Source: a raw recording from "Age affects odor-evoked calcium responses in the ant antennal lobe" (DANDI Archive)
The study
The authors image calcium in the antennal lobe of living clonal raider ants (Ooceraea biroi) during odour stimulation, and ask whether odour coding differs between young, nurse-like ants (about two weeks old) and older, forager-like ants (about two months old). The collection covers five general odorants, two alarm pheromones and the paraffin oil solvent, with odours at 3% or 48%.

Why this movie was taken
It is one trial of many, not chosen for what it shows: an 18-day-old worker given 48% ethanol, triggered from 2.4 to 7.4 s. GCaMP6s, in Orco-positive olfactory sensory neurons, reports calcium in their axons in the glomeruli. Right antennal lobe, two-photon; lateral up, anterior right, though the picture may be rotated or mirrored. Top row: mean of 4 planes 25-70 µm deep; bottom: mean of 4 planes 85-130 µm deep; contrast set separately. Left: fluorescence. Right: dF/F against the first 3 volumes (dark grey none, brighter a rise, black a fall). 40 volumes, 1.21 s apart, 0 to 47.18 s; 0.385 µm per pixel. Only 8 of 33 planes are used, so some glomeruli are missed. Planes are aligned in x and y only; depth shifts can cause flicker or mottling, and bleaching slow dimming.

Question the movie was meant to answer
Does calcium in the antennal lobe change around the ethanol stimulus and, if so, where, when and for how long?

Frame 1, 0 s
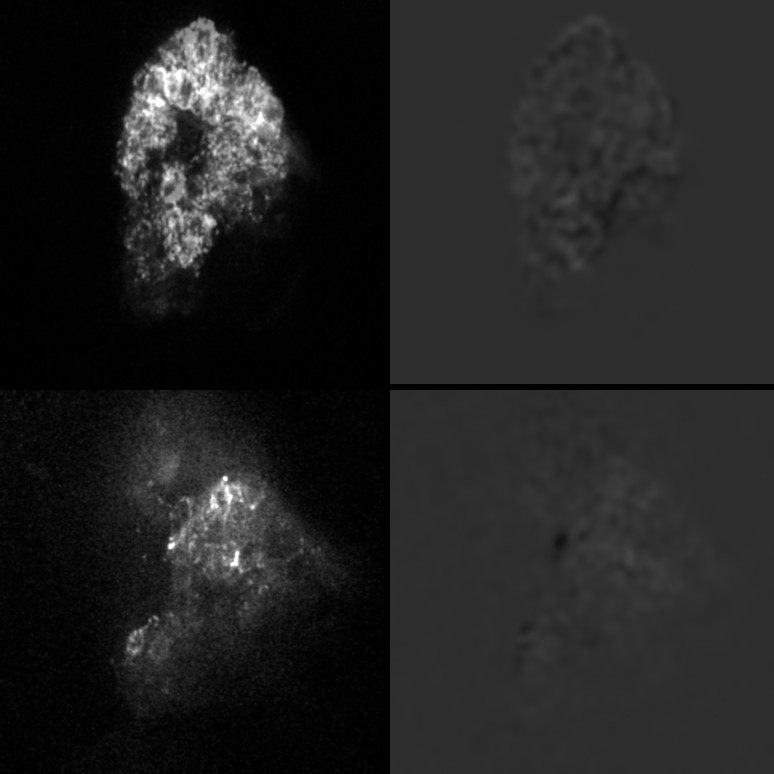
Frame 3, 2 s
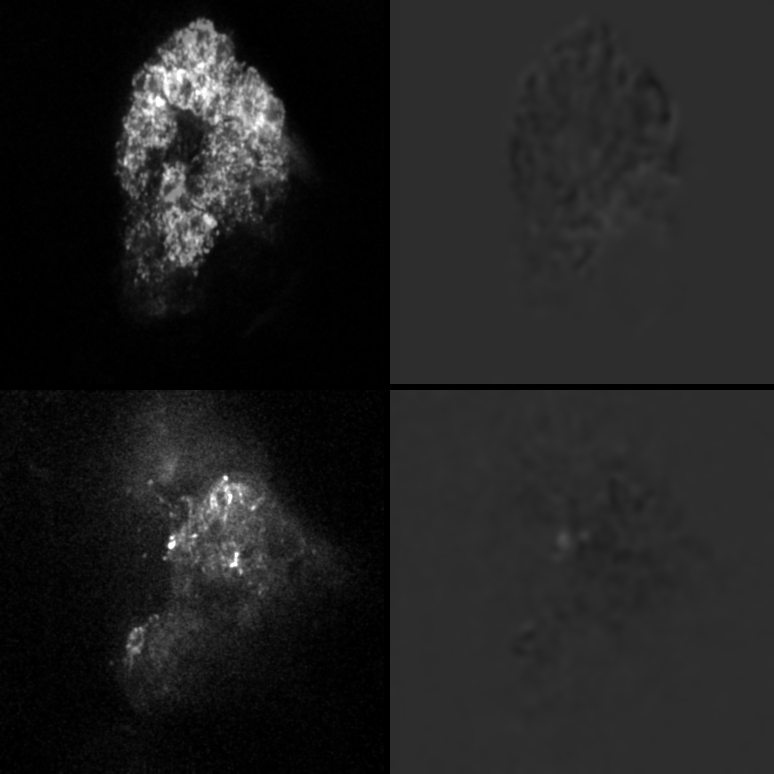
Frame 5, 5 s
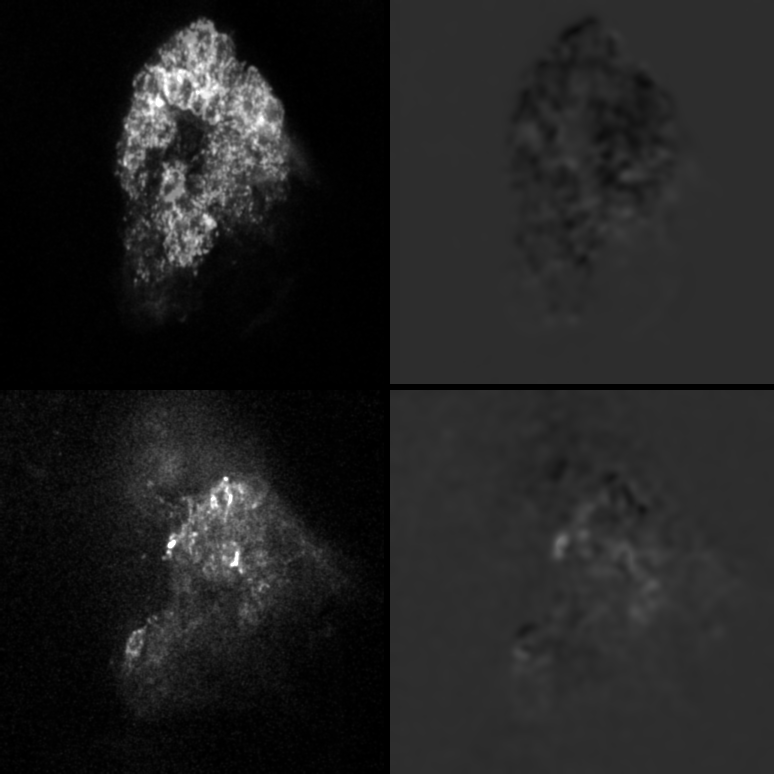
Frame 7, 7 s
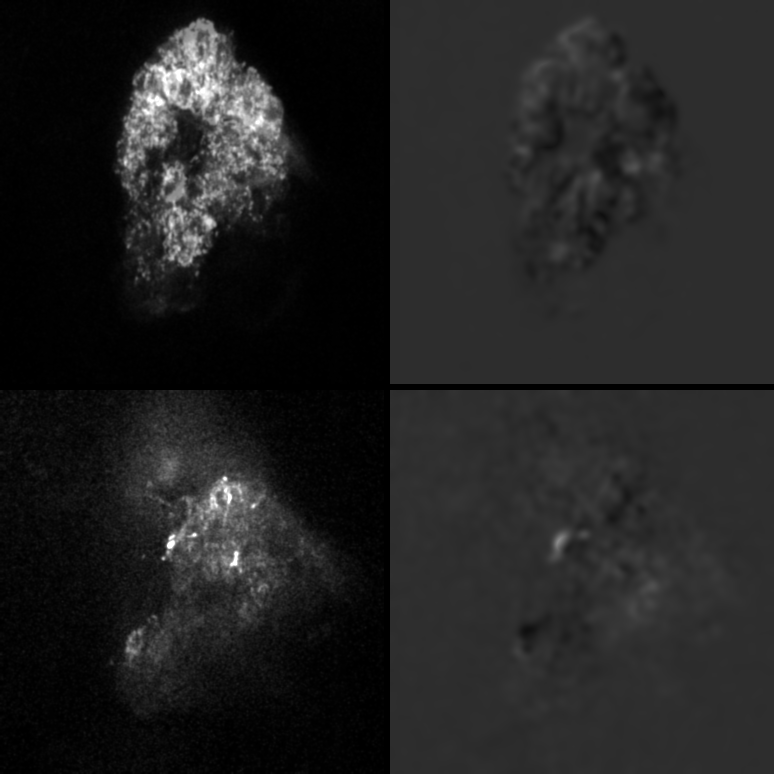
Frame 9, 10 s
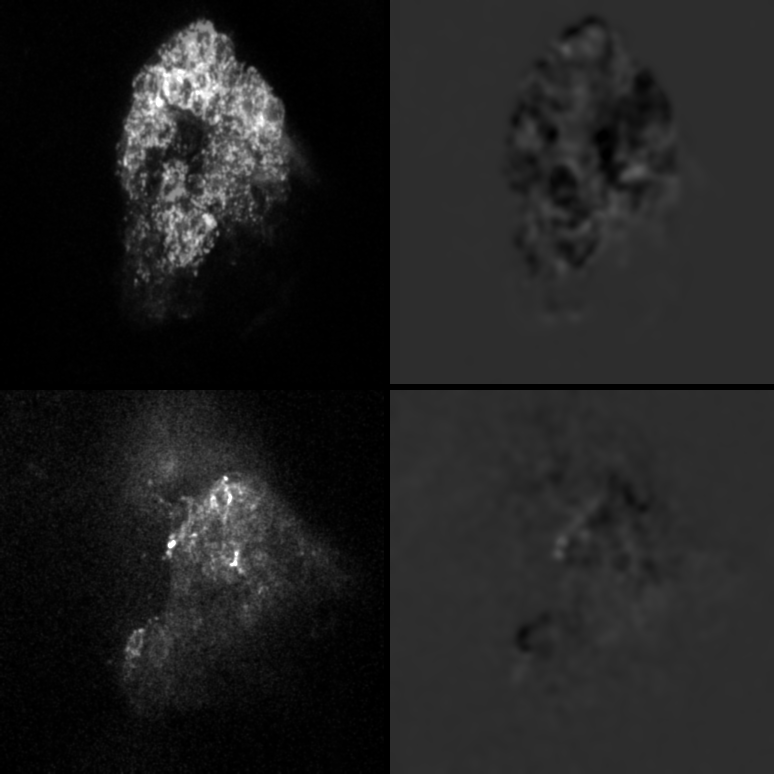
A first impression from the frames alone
Broad weak rise across the lateral shell without any standout glomerulus. Seen: the lateral shell climbs about 10 percentage points between 5 and 7 s, stays up at 8 s and is largely back by 10 s, with fine texture unchanged. By the summary's cross-trial comparison, this region also rose in a repeat trial and in two other young ants, but not with two other odour trials. Inference: many inputs may be weakly recruited together, by low-affinity ethanol binding, shared presynaptic modulation or electrical/ionic coupling; the apparent breadth may also come from averaging four planes and out-of-focus light from a strong unsampled glomerulus.

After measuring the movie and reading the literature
Weak ethanol response in one antennal-lobe region
In this ant, ethanol vapour is followed by a small, real brightening on the lateral side of the smell centre; it is partly mixed with tissue movement and most likely a faint version of the patchy ethanol response seen more strongly in two other young ants, so no new mechanism is needed.

Two tests that would settle this could not be run: a solvent trial and separate planes. What follows is limited by that.

The first reader saw the lateral part of the antennal lobe brighten weakly about when ethanol arrived. That brightening is there, but smaller, less purely lateral and less sharply ended than described. The lateral third steps up 7 points between frames 4-5 and 7-8, and 0 of 21 later windows match it. Core and rim rise equally and in-plane movement is at most 0.3 px. However, part is rebound from a lobe-wide dip, the rest of the lobe also rises 2.5 points, and the drop at frame 9 occurs everywhere.

Breadth is only weakly supported: 78% of lateral tiles rise, where chance windows reach 72%, and half the positive signal lies in 16% of the lateral area.

The excess of lateral over rest appears in 4 of 4 ethanol movies from 3 young ants. In one of the other ants the region holds intense separate patches; in the other, a wider patchy band. The present map matches both other ants over the whole lobe (r=0.32 and 0.40; chance maximum 0.08), and the match survives removal of late drift patterns (0.32 and 0.35). Ethylpyrazine stays flat laterally, but in an old ant at low dose; 3-hexanone in the same ant also raises the lateral third, by 5 points, while raising the rest more.

Several measurements go against this reading. Within the lateral third only 1 of 2 other ants matches beyond chance. The map also resembles this trial's later drift, even with separate baselines (r=0.49 whole, 0.60 lateral). The same-ant repeat loses its match to the other ants once drift is removed, so it is weak support. A single blurred blob describes half of the lateral pattern. Averaging planes 15 um apart, smoothing and uncorrected depth motion could therefore have produced the sheet-like look and some of the rise; whether they produced all of it cannot be ruled out, though I think it unlikely.

Inferred, at about 65%: a weak response of laterally grouped ethanol-sensitive glomeruli, blurred by the projection and mixed with depth motion. Electrical, ionic or presynaptic spread is untested and has no specific support.

The source paper counts ethanol-activated glomeruli and points to Figure S3, which I could not view. Odour-specific glomerular clusters are known in another ant, and wider recruitment at high concentration in honeybees. What may be left as new is only the lateral position in three ants, and that may already be in Figure S3. This is an ordinary finding.

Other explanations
(a) Depth motion, focus change or bleaching alone (about 20%). For: lobe-wide dip at frames 4-5 and drop at frame 9; frames 7-8 map resembles the late map with independent baselines. Against: step outside all 21 late windows, core equals rim, whole-lobe match to other ethanol ants survives drift removal. It very likely explains part of the size and the sharp return.
(b) Airflow, humidity or mechanosensory response (about 5%). Against: 3-hexanone and ethylpyrazine maps do not match; the Methods say baseline was constant under paraffin oil. The ethylpyrazine ant is old and at 3%, a poor control. Untested with solvent.
(c) One strong unsampled glomerulus blurred into the shell (about 8%). For: a single round blob fits 49% of the lateral map here and 60% in the strongest responder. Against: the fit leaves half the variance and 4 peaks exceed half maximum here (2, 5 and 6 in the other ethanol movies), though noise can add peaks; patches look separate in the strong ants.
(d) Truly diffuse electrical, ionic or presynaptic recruitment (about 2%). Untested, no specific evidence; published ephaptic interaction in fly sensilla is inhibitory (PMC6451019, abstract only).

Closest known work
Nearest opened: PMC11265976 (source; text by keyword): same data; counts ethanol-responsive glomeruli and reports broad responses for two other odours. Left as new: only the lateral position in these three ants, and that may already be visible in Figure S3.
PMC2841603 (opened, passages): Camponotus fellah; aliphatic odours activate particular glomerular clusters and short-chain primary alcohols group together; but projection neurons, another ant, and no ethanol stimulus in the passages read.
PMC10317235 (opened, passages): honeybee; recruited glomeruli increase with concentration; projection neurons.
PMC8691435 (opened, passages): honeybee glomeruli respond to clean air; supports rival (b) in principle.
PMC3527413 (opened, passages): Orco and ethanol preference in Drosophila; behaviour, no map.
PMC6451019 (abstract only): ephaptic inhibition in fly sensilla.
Hart et al. 2023, Cell (PMC10334690): could not be opened; cited by the source for this odour panel, may show ethanol maps.

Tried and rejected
Edge motion alone rejected: core and rim equal. In-plane motion rejected: at most 0.3 px, corrected gain +6.4. Saturation rejected. Return by 10 s as calcium decay not accepted: lobe-wide. The worry that the likeness to the late map (r=0.59) came only from a shared baseline was tested and rejected: it stays at 0.49-0.60 with separate baselines, which counts against my reading. Same-ant repeat as firm spatial support withdrawn: its match to the other ants falls to 0.07-0.13 after drift removal. Deep row under the same x/y region too noisy. Checks (last movie) and 32 ended in code errors; a check completed the missing measurements. Literature searches found no ethanol map for ant sensory axons.

